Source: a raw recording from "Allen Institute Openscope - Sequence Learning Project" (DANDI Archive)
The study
Head-fixed mice on a running wheel passively watch three 2 s greyscale natural movie clips (A, B, C) while a two-photon microscope images four visual cortical areas at two depths each. Random-order sessions come before and after training with the fixed order A-B-C. The project asks whether cortical neurons come to predict a learned sequence, and whether this is common to several areas.

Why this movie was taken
It is one excerpt of many, not chosen for its content. It shows repeats 177-187 of 500, 18 min into a training session (2 earlier ones on record). Awake male mouse 703100, 139 days old, Cux2-CreERT2;Camk2a-tTA;Ai93(TITL-GCaMP6f); V1, 182 µm deep. GCaMP6f in upper-layer excitatory neurons brightens when a cell fires. Left: fluorescence. Right: same field as dF/F against each pixel's median in this clip, 0% black to +48% white; flickering speckle is noise. 142 frames, about 0.42 s apart, 0-59.25 s; 1.19 µm per pixel. Clips run back to back: A starts at 0.8 s and every 6 s after, B 2 s and C 4 s later. The 3 s mean running speed is 8-31 cm/s, lowest at 9-12 s. Four raw frames are averaged per frame, smoothed and motion-corrected, so brief events are blurred; bleaching is uncorrected.

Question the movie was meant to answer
Which cells change in fluorescence, when, and is there any consistent relation to the clips or to running?

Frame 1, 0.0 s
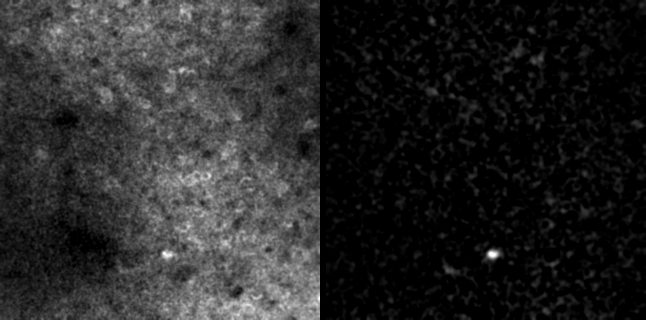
The tissue is layer 2/3 of primary visual cortex in an awake mouse, where excitatory pyramidal neurons carry GCaMP6f. Spikes open voltage-gated calcium channels, calcium binds the sensor and the cell brightens; the signal then outlasts the spikes by several hundred milliseconds. These neurons combine thalamic and layer 4 visual drive with recurrent and feedback input, under inhibition from unlabelled interneurons, and in other mouse V1 studies running changes their gain. The experiment asks whether repeating A-B-C makes their firing reflect the expected order as well as the current image.

In the fluorescence view, faint rings are cell bodies whose nuclei largely exclude the sensor, set in a glow of labelled dendrites and axons. Small dark gaps are probably unlabelled cells or vessels, and the broad dim region probably lies under a surface vessel.

The population is sparsely active now, in the last second of a clip C. One compact, roughly soma-sized source stands far above its own median and is bright in raw fluorescence too, so it has probably just fired a burst, although a calcium event in a thick dendrite is possible. Its onset precedes the excerpt, so C cannot yet be called its trigger. A few faint rings and arcs nearby barely exceed noise.

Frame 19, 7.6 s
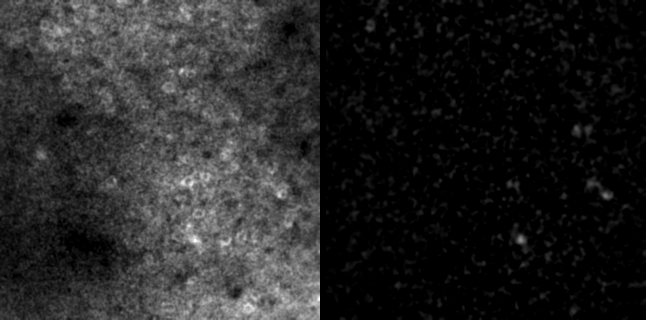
Different layer 2/3 neurons fire in turn, a few at a time, so activity stays sparse as the mouse watches A, B, C and the next A. The source active at the start is back near its median by 1.3 s, as expected when calcium is cleared after a brief burst. It stays quiet through the whole of the next C, which argues against a reliable C response.

Four bursts stand out, none confined to the middle of a clip. A neuron near the edge of the field peaks as A begins at 0.8 s, with thin processes that are probably dendrites. A soma at the end of a central row exceeds the dF/F scale at 2.5-2.9 s, across the change from A to B, and has faded by 3.8 s. A small lower neuron fires at 4.6 s, just before C, and an upper soma at 6.7 s, just before A. A compact upper soma is weakly active at 3.4-3.8 s, in B.

The upper soma and the edge neuron were active around both C-to-A changes, and a cell near the lower edge was weakly active at 1.3 and 7.1 s. Two repeats only hint at time-locking, and nothing yet tests running.

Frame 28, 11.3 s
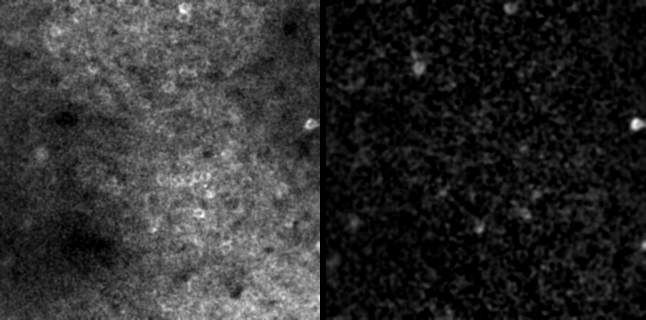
One layer 2/3 neuron fires across the change from A to B for the second time running. It is the end-of-row soma of 2.5 s: quiet at 7.6 s, its cytoplasmic ring brightens at 8.4 s, exceeds the dF/F scale at 8.8 s, is much dimmer at 9.2 s and is near baseline by 10.1 s, a time course that suits a short burst followed by calcium clearance. Since it was rising before B began, B cannot have started it. Late-A input, anticipation of B and ongoing activity all remain possible.

The compact upper soma of 3.8 s is weakly active again at 9.2 s, 0.4 s into B, as a B response would be. After a quieter sample at 10.1 s, a compact central neuron goes beyond the scale at 10.5 s, 0.3 s before C, and is already dimming at 10.9 s, so C did not start it.

At 11.3 s several other cells are active, one strongly, and these could be early C responses. The diffuse signal rises by under 2% across the field then; rings stay sharp, so neuropil activity is likelier than a focal shift.

Strong events persist through the slowest running, so slowing does not silence the population, but one such period cannot test modulation.

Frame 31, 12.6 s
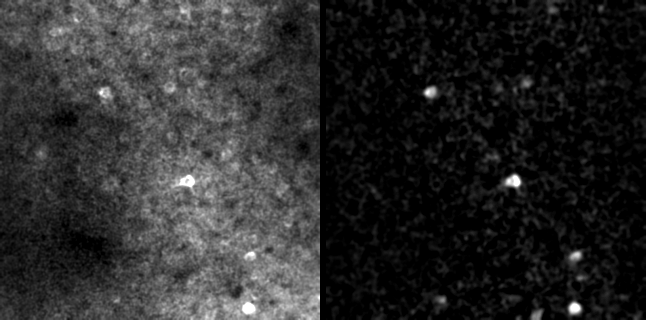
Layer 2/3 neurons fire in staggered succession through C, which suits cells each driven by a brief feature of a changing scene; in other mouse V1 work natural movies evoke such sparse, well-timed firing episodes (PMC8397750). The strong cell of 11.3 s has mostly faded by 11.8 s, when several others light up. One of these brightens further at 12.2 s, and all are near baseline by 12.6 s, so each probably fired only briefly. Two upper cells repeat weak events of the previous C: one at 11.8 s, close to its phase at 5.9 s, and one that builds to 12.6 s, late in C as at 6.3 s.

Two lower neurons also build up to 12.6 s, suggesting continued spiking. A central neuron goes from no clear signal to beyond the dF/F scale within one sample, with a dark nucleus in a bright cytoplasmic ring and a short extension, perhaps a proximal dendrite. That points to an intense burst in the soma.

All this precedes the next A by at least 0.2 s, so A's images cannot be the cause. Late-C drive, anticipation of A and ongoing firing remain possible; recurrence near 18.6 s would favour time-locking.

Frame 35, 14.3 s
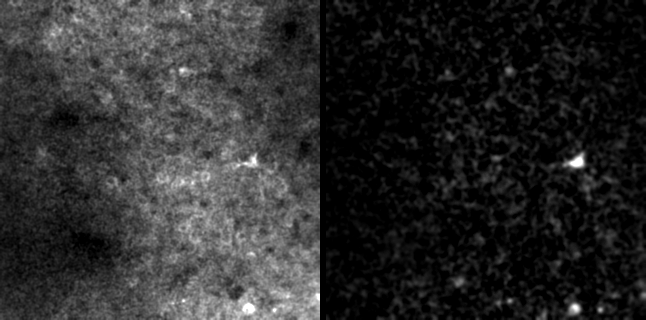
Layer 2/3 activity carries across the C-to-A change at 12.8 s as a mixture of sustained, repeated and brief firing. Two neighbouring cells that were rising before A stay bright into it. One is strong until 13.9 s and much dimmer by 14.3 s, while the other is still strong at 14.3 s. They probably kept spiking for over a second, but because they began before A, its images cannot have started them. The longer-lasting one is the lower-edge cell that was weakly active early in A at 1.3 and 7.1 s.

The central neuron fades by 13.0 s, exceeds the dF/F scale again at 13.4 s and is much weaker at 13.9 s. Two separate bursts are likely, since rings stay sharp and the sustained pair did not dim with it. Only the second burst could reflect early A. The upper soma that fired around the last two C-to-A changes is silent at this one.

Other cells light up for one or two samples each, the strongest an upper soma at 13.9 s, 1.1 s into A. At 14.3 s a new neuron brightens strongly in its tapering soma and a process, probably a dendrite filled with calcium by somatic spiking. Recurrence near 19.9 and 20.3 s would favour A-locked responses.

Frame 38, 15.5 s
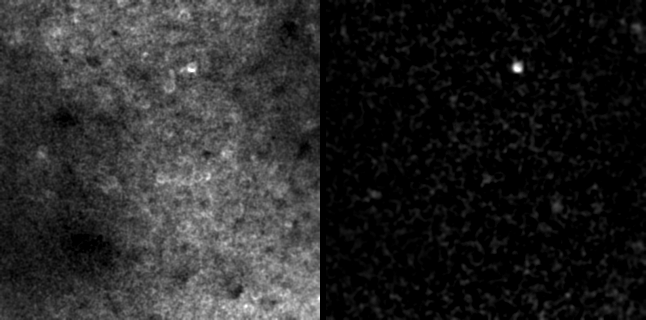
The end-of-row neuron fires around the A-to-B change for the third cycle running. As the tapering neuron fades, much dimmer by 14.7 s and gone by 15.1 s, this ring-shaped soma goes from no clear signal to beyond the dF/F scale at 14.7 s. It is a weaker ring at 15.1 s and near baseline at 15.5 s, probably because calcium cleared after a strong burst. It is the cell that burst at 2.5 and 8.8 s, so its firing keeps time with the sequence.

B starts only at 14.8 s, so its images cannot have triggered the burst. Late-A images could drive it, and so could anticipation of B; a fixed order cannot separate them.

Two lower cells lose most of their signal by 15.1 s while other rings stay sharp, so loss of focus is unlikely. At 15.5 s, 0.7 s into B, the compact upper soma of 3.8 and 9.2 s brightens again, more strongly. A B response that recurs in three Bs at 0.4-1.0 s is the simplest reading.

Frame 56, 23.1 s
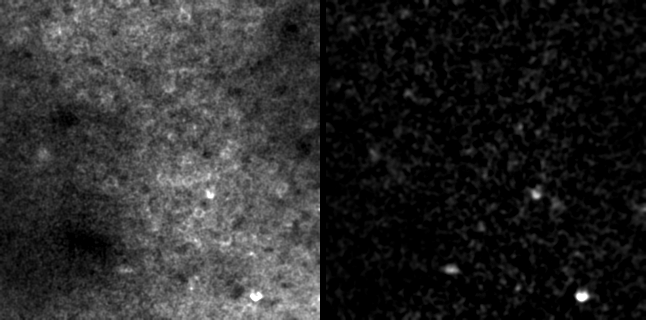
Several layer 2/3 neurons now keep time with the sequence. The compact upper soma of the earlier Bs is active at 21.4-21.9 s, making four Bs in a row, with strength that varies. The end-of-row soma brightens late in A at 20.6 s, more weakly than before, its fourth A-to-B change in a row.

The compact central neuron fires at 16.4 s, 0.4 s before C, and again at 23.1 s, 0.3 s into the next C, as it did at 10.5 s. Late B, anticipation and, in the latest cycle, early C could drive it; C's images cannot have caused the first two. The strongest burst of the interval comes at 22.7 s, just before C, in the small lower neuron of 4.6 s, which was weak at 16.4-16.8 s. These two cells share a phase but not their good and bad cycles.

The upper C-to-A soma returns at 18.5-18.9 s, and an upper-corner cell at 19.8 s repeats its 1.7 s event, about 1 s into A. Other strong firing at 18.1, 21.9 and 23.1 s comes from cells not clearly active before.

The central neuron of 12.6 s is silent near 18.6 s, as are the upper cell of 13.9 s and the tapering one of 14.3 s around 20 s, so locking is far from universal.

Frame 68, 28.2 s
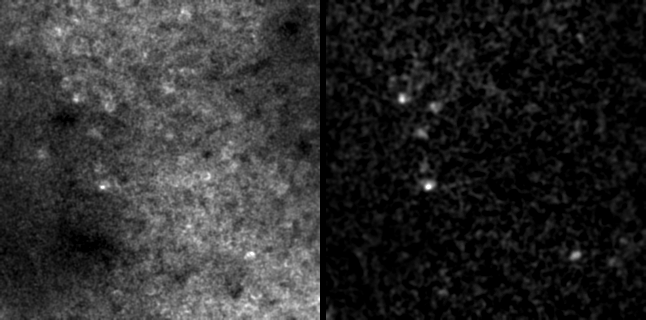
Layer 2/3 activity alternates between near-silence and short clusters of firing cells, some of them now recognisable. The cells bright at 23.1 s are close to baseline by 24.0 s, mid-C. Two upper somata exceed the dF/F scale at 24.8 s, as A begins; both also fired around 18.5-18.9 s, and one was rising by 24.4 s. The central soma, strongest at 25.2 s, is the neuron of 12.6 s. It skipped the change near 18.8 s, so its C-to-A firing is intermittent. All three had begun before A's images could act, leaving late C, anticipation or ongoing firing.

The upper-corner cell fires at 25.6 s, 0.8 s into A, as at 1.7 and 19.8 s, which supports an A response. The end-of-row neuron stays silent at the A-to-B change, the first it has missed.

Two other upper somata are beyond the scale at 26.9 s, 0.1 s into B, so late A or ongoing firing probably started them; they are dimming at 27.3 s while three or four cells newly light up. Two of those repeat weaker events early in B at 3.4 and 9.2 s and are plausibly B-driven.

From 27.7 to 28.2 s a separate cluster fires, with a diffuse rise of about 1.5% that is probably neuropil activity.

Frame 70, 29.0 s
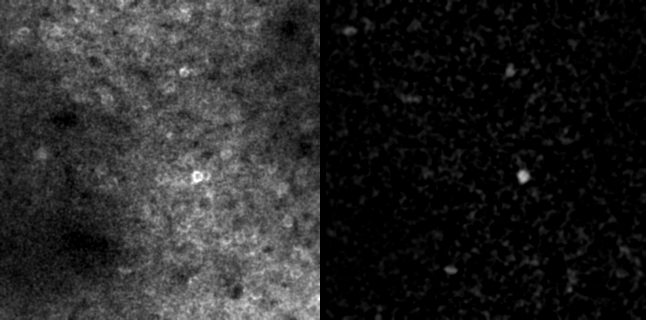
Layer 2/3 firing moves to another set of neurons as B gives way to C. The strongest soma of the 28.2 s cluster is lost from dF/F within one sample, and its upper members dim through 28.6 s and are near baseline by 29.0 s. They probably fired briefly and then cleared their calcium.

At 28.6 s, 1.8 s into B, the small lower neuron exceeds the dF/F scale. It burst at the same phase at 4.6 and 22.7 s, so this is time-locked firing that precedes C's images; late-B drive or anticipation of C could explain it. An upper ring-shaped soma is strongly active at 28.6 s too, but it previously fired at 11.8 and 23.5 s, 0.7-1.0 s into C, so its timing is looser. Both cells are much weaker by 29.0 s, suggesting short bursts.

At 29.0 s a central soma, with no clear signal at 28.6 s, becomes a sharp cytoplasmic ring. Its onset could fall just before or just after C begins, so an early C response is only possible. The compact central neuron of 10.5, 16.4 and 23.1 s shows no clear signal here, so even a time-locked cell can miss a cycle while the lower one fires.

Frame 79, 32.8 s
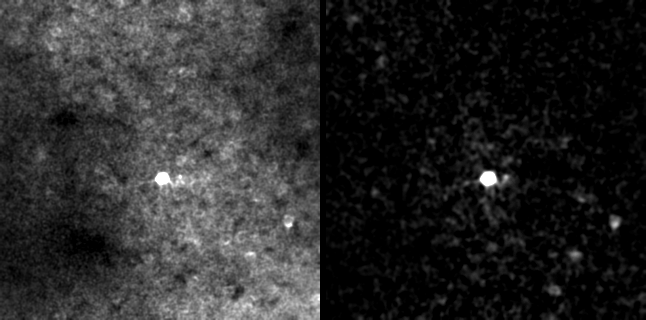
Layer 2/3 firing keeps moving between neurons through C and A, then ends in one of the strongest bursts so far. The central ring of 29.0 s fades by 29.4 s, when two other somata light up strongly, 0.6 s into C and so plausibly C-driven; both are near baseline by 30.3 s. At 29.8 s two upper cells of the 11.8 s group fire again, about 1 s into C, and the upper C-to-A soma returns at 30.7 s. A lower central cell is active 0.3 s into A and dims by 31.5 s, as at 7.1-7.6 s.

An upper soma exceeds the dF/F scale at 31.9 s, 1.1 s into A. It is not the upper cell of 28.6 s but the one that fired at the same phase of A at 13.9 s, with only a faint signal at 29.0 s, so it is a candidate A cell that skips cycles.

At 32.8 s, just as B begins, the end-of-row neuron far exceeds the scale, with thin processes that are probably calcium-filled dendrites; a row neighbour also brightens slightly beside it. It was near baseline at 32.4 s and fired at four of the five earlier A-to-B changes. Late-A drive or anticipation explains such timing better than chance. The faint haze around it could be finer dendrites or nearby neuropil.

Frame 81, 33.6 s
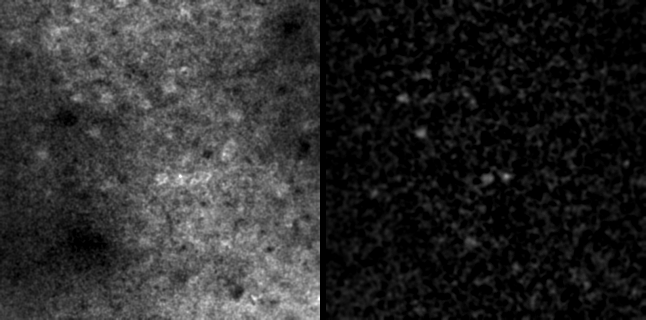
The end-of-row neuron clears the calcium from its burst as B gets under way. Its soma still exceeds the dF/F scale at 33.2 s but covers a smaller bright area, and by 33.6 s only a weak signal remains. The scale hides the early decay, so the last drop looks steeper than it probably was. The processes and haze fade first, already gone at 33.2 s. This suits thin dendrites, whose high surface-to-volume ratio speeds calcium removal, although a brief neuropil event would look similar. At 33.6 s its neighbour in the row is brightening.

A lower soma, moderately active as B begins, brightens by 33.2 s and is near baseline at 33.6 s. It was already active at 32.8 s, so B cannot have started it, though early B may have prolonged its firing. Three other cells active at 32.8 s also lose most of their signal by 33.2 s.

A corner cell is modestly active at 33.2 s, 0.4 s into B, as in earlier Bs at 3.4, 9.2 and 27.3 s. At 33.6 s two weak upper cells also repeat B-phase events, of 27.7-28.2 s. B thus recruits a few recurring cells, without a surge across the population.

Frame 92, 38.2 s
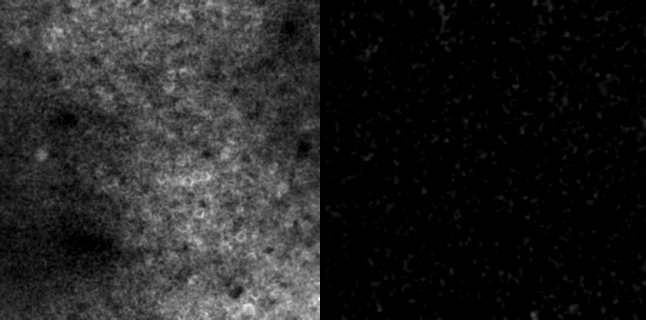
Layer 2/3 activity passes through B, C and A in successive small groups, many of them seen before, then falls nearly silent. At 34.5 s, late in B, the small lower neuron exceeds the dF/F scale, its third B-to-C change in a row, and an upper soma fires strongly. Both are near baseline at 35.3 s, 0.5 s into C, when two neighbouring lower cells are bright, as at 23.5 s in an earlier C. At 35.7 s an upper-edge cell fires as at 11.8 and 29.8 s, 0.9-1.0 s into C, beside a second strong burst. These repeats suit C responses.

Firing then bridges C to A. In the central row, the ring of 29.0 s is active at 36.1 s; its immediate neighbour, the central neuron of 12.6 and 24.8 s, follows by 36.6 s and at 37.4 s. The lower-edge cell builds from a ring at 36.1 s to beyond the scale by 37.0 s, and one of the paired lower cells is bright beside it, reviving the sustained pair of 13 s. A, starting at 36.8 s, cannot have begun these events, though it may have prolonged them.

By 38.2 s these signals have almost cleared. The diffuse signal falls by about 2% while rings stay sharp, so a genuine lull in surrounding neuropil is likelier than defocus.

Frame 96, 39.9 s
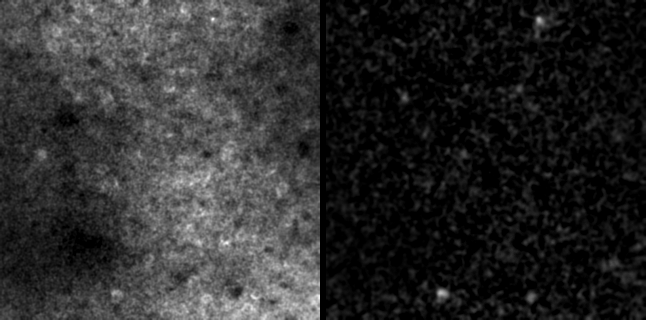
Layer 2/3 leaves its lull with a burst of firing across the A-to-B change. At 38.7 s, just before B, an upper soma and another near the edge of the field are very bright, and several upper neighbours are weaker. B cannot have started these events; late A, anticipation or ongoing firing could. The diffuse signal recovers at the same time, as surrounding neuropil becomes active again.

By 39.1 s, 0.3 s into B, both bright somata are dimming while other neurons light up. One is the corner cell that was active early in most earlier Bs, so a B response is likely for it and plausible for the rest. The end-of-row neuron of 32.8 s is only weakly active at 39.1 s, about a quarter of its earlier size and without visible processes. Its timing holds, but its strength varies greatly. Most cells are near baseline at 39.5 s, as calcium clears.

At 39.9 s, 1.1 s into B, an upper soma and two lower cells brighten. The upper one is not the compact B-phase soma of 3.8-21.9 s, which has now been silent for three Bs. Rings keep their sharpness, so this thin activity is probably real.

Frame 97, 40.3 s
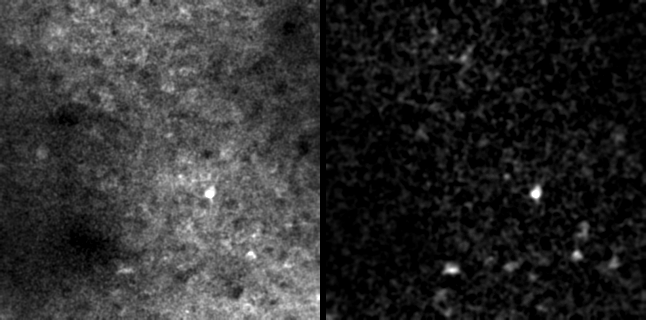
The compact central neuron fires late in B again. It shows no clear signal at 39.9 s and exceeds the dF/F scale by 40.3 s, with its soma also standing out in fluorescence. It is the cell that fired around the B-to-C changes at 10.5, 16.4 and 23.1 s and, more weakly, at 35.3 s. It probably fired a burst within this interval; the slight taper could be the base of a dendrite. Rings keep their sharpness, so a focal shift is an unlikely cause.

The small lower neuron, another regular at this change, is rising with it, and several lower cells brighten more modestly. The upper soma and two lower cells of 39.9 s have mostly faded, which suits brief firing followed by calcium clearance.

These onsets come 1.1-1.5 s into B, so a feature late in the clip could drive them. C starts only at 40.8 s, so its images cannot; anticipation of C remains possible. The central neuron's onset has varied from about 0.5 s before C to 0.5 s after it, so its lock to the sequence is loose.

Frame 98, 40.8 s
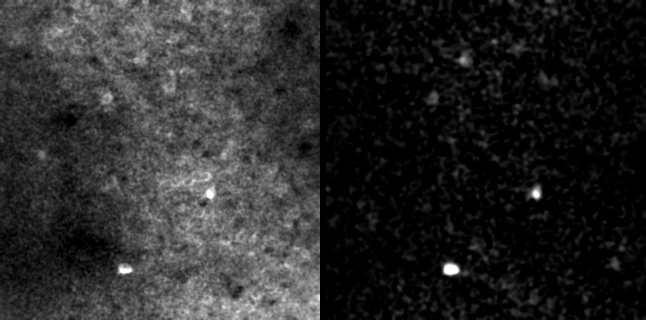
Layer 2/3 firing narrows to two strongly active neurons as B gives way to C. The small lower soma, only moderately bright at 40.3 s, now exceeds the dF/F scale across its whole body, in its strongest event so far. It probably kept spiking through the last 0.4 s of B, building calcium faster than the cell could clear it. It also burst just before C at 4.6, 22.7, 28.6 and 34.5 s, so chance is an unlikely explanation. C is only starting, so its images cannot have driven this rise; late-B input or learned anticipation of C could, and the fixed order leaves both open.

The compact central neuron stays bright, but over a smaller area, as expected if its burst has slowed and calcium is being cleared. Most of the weaker lower cells return to near baseline, so they probably fired only briefly. Neighbouring central rings stay sharp in fluorescence, arguing against gross defocus.

Two upper cells are weakly active, both already faint at 40.3 s. Few cells therefore mark this change, but some of them are the same from cycle to cycle.

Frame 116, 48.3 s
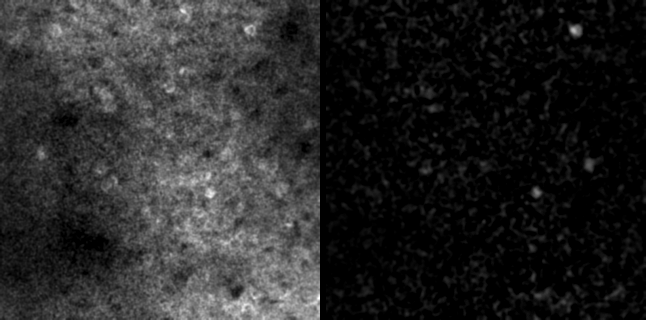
Layer 2/3 repeats much of its previous cycle. The small lower neuron bursts at 46.6 s, 0.2 s before C, and is already dimming at 47.1 s. The compact central neuron is weakly active from 46.2 s and stays so to 48.3 s, 1.5 s into C. Both started before C, so its images did not trigger them; late-B drive or anticipation could. Both are weaker than at 40.3-40.8 s, so their drive probably varies.

The source that was bright at the very start fires strongly at 41.6 s, 0.8 s into C, and weakly at 47.5 s, after failing in most intervening Cs. In the central row, the ring of 36.1 s is active again at 42.0 s, late in C, but the neighbour that followed it then stays silent; a different row cell is faintly active at 43.3 s. The upper C-to-A soma fires at 42.9 s.

Only weak cells appear late in A at 44.5 s. The compact B-phase soma returns at 45.4-45.8 s, after missing three Bs. At 48.3 s the strongest cell is an upper soma that also fired late in C at 6.3 and 30.7 s.

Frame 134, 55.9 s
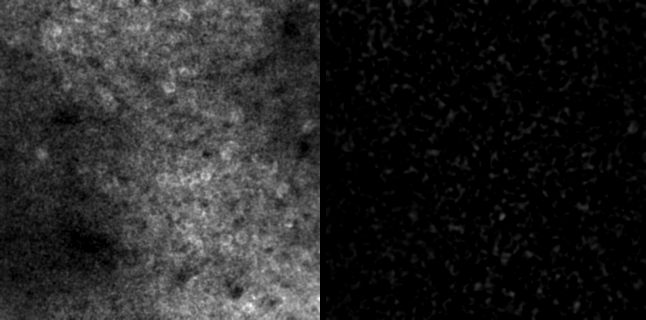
Layer 2/3 again fires recurring cells at each clip change. As C ends at 48.7 s, the edge neuron of 0.8 s bursts with thin, probably dendritic processes, beside the upper C-to-A soma. The upper A cell of 13.9 and 31.9 s is beyond the dF/F scale at 50.0 s, 1.2 s into A, having started by 49.6 s.

The end-of-row neuron brightens at 50.4 s, exceeds the scale at 50.8 s as B begins and stays bright at 51.3 s, again with thin processes at its peak. A lower soma and a third cell above join it. B cannot have started this; late A or anticipation could.

The compact central neuron is quiet from 49.6 to 52.1 s, then beyond the scale at 52.5 s, 0.3 s before C, together with the small lower neuron. C's images did not start either, and the central cell keeps a strong signal to 53.4 s, 0.6 s into C. The brighter neighbour of 53.4 s is a third neuron. It fired at the same phase at 29.4 and 47.5 s, which makes it a candidate early C cell.

At 55.9 s, 1.1 s into A, the population is nearly silent. Sharp rings argue against lost focus.

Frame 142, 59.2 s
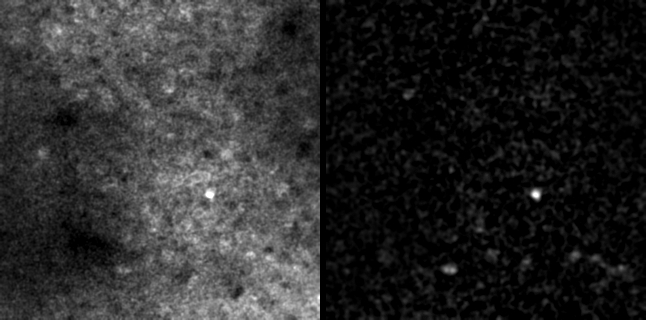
Layer 2/3 leaves its late-A lull with familiar cells firing in their usual order. The end-of-row neuron is quiet at 56.3 s, beyond the dF/F scale at 56.7 s, just before B, dimmer at 57.1 s and barely visible by 57.6 s, suggesting a short burst. B cannot have started it; late A or anticipation could. Its companion of 50.8 s, a cell above the row, fires with it again. The compact upper soma of the earlier Bs fires at 57.6 s, 0.8 s into B.

At 58.4 s, 0.4 s before C, the compact central neuron and the small lower neuron are both bright. As C begins at 58.8 s the lower one goes far beyond the scale, then dims by 59.2 s. The central one weakens at 58.8 s and strengthens again at 59.2 s, suggesting a second burst. C started neither event, though it could have contributed to that second burst.

Overall, firing is sparse, but many cells return at fixed phases of the sequence with variable strength and occasional misses. The number of active cells shows no relation to running speed in this minute.

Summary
Layer 2/3 pyramidal neurons integrate visual, recurrent and feedback input under inhibition. Spiking admits calcium, GCaMP6f brightens, and the signal fades as calcium is cleared. Here a few cells were active at a time, most for about a second or less, so activity passed between small groups with near-silent gaps (for example 38.2 and 55.9 s).

This succession largely repeated with the 6 s sequence. One neuron at the end of a central row fired around the A-to-B change, a compact central neuron and a small lower one around B-to-C, and an upper soma around C-to-A. Other cells recurred inside a clip, such as an upper soma in B (3.8, 9.2, 15.5, 21.9, 45.4, 57.6 s). Strength varied and each cell missed some cycles. A few cells stayed bright longer, including two neighbours spanning C to A at about 13 and 37 s.

Diffuse signal also followed the clips, falling by about 1% some 0.5 s into A and peaking about 0.5 s into C in most cycles. No large field-wide surge occurred.

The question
Largely answered for the clips. About half of 94 active sources repeated at a preferred phase of the sequence more than expected by chance; refolding the same signals at 5.1 or 7.1 s left one. The end-of-row neuron fired clearly at seven of ten A-to-B changes (2.5, 8.8, 14.7, 20.6, 32.8, 50.8, 56.7 s) and weakly at 39.1 s. The lower neuron fired strongly at eight of ten B-to-C changes (4.6, 22.7, 28.6, 34.5, 40.8, 46.6, 52.5, 58.8 s), each time starting before C. The compact central neuron joined at most of them, and the upper soma at eight of ten C-to-A changes. Where firing began before a clip, that clip's images did not start it.

Late images of the preceding clip and learned anticipation both predict this, and the fixed order cannot separate them. In a random-order recording from the same mouse four days later, sources followed the clip being shown far more often than the clip before it (42 against 7 of 70). Image drive is therefore probably the main source of such timing, though these particular cells could not be matched across days.

The number of active cells was unrelated to running speed across twenty 3 s averages. The mouse ran throughout, so rest could not be compared, and a weak effect could be missed.

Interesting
1. The central and lower neurons share the B-to-C change, but not their strong and weak cycles: the lower one was silent at 10.5 s and strong at 28.6 s, when the central one was the reverse. They probably share a stimulus-timed input with independent gain. Confidence is high for the shared timing, low for the independence, with ten cycles. In other mouse V1 work, firing episodes during a natural movie keep their timing while their gain changes across weeks (PMC8397750). Compute trial-by-trial correlations over all 500 repeats; random-order sessions, where B is not always followed by C, would separate B drive from expectation.

2. Thin processes brighten with strongly active somata at 0.8, 14.3, 32.8, 50.8 and 56.7 s. The last three belong to the end-of-row neuron and emerge from it each time it peaks, so they are probably its dendrites, filled with calcium during bursts, perhaps affecting plasticity. Confidence is moderate to high. Faster imaging of sparsely labelled cells, with somatic recording, would test this.

3. The diffuse signal stayed within about 2% of its median. In other work epileptiform events were seen in one of seven Cux2-CreERT2;Camk2a-tTA;Ai93 mice (PMC5604087); none was evident here. The small clip-locked rise and fall came without loss of focus and was larger in bright tissue than in dark vessels, which suits neuropil activity better than stray screen light. Confidence is moderate, since averaging blurs brief events. Screen the unaveraged session, record local field potentials and compare with random-order sessions.

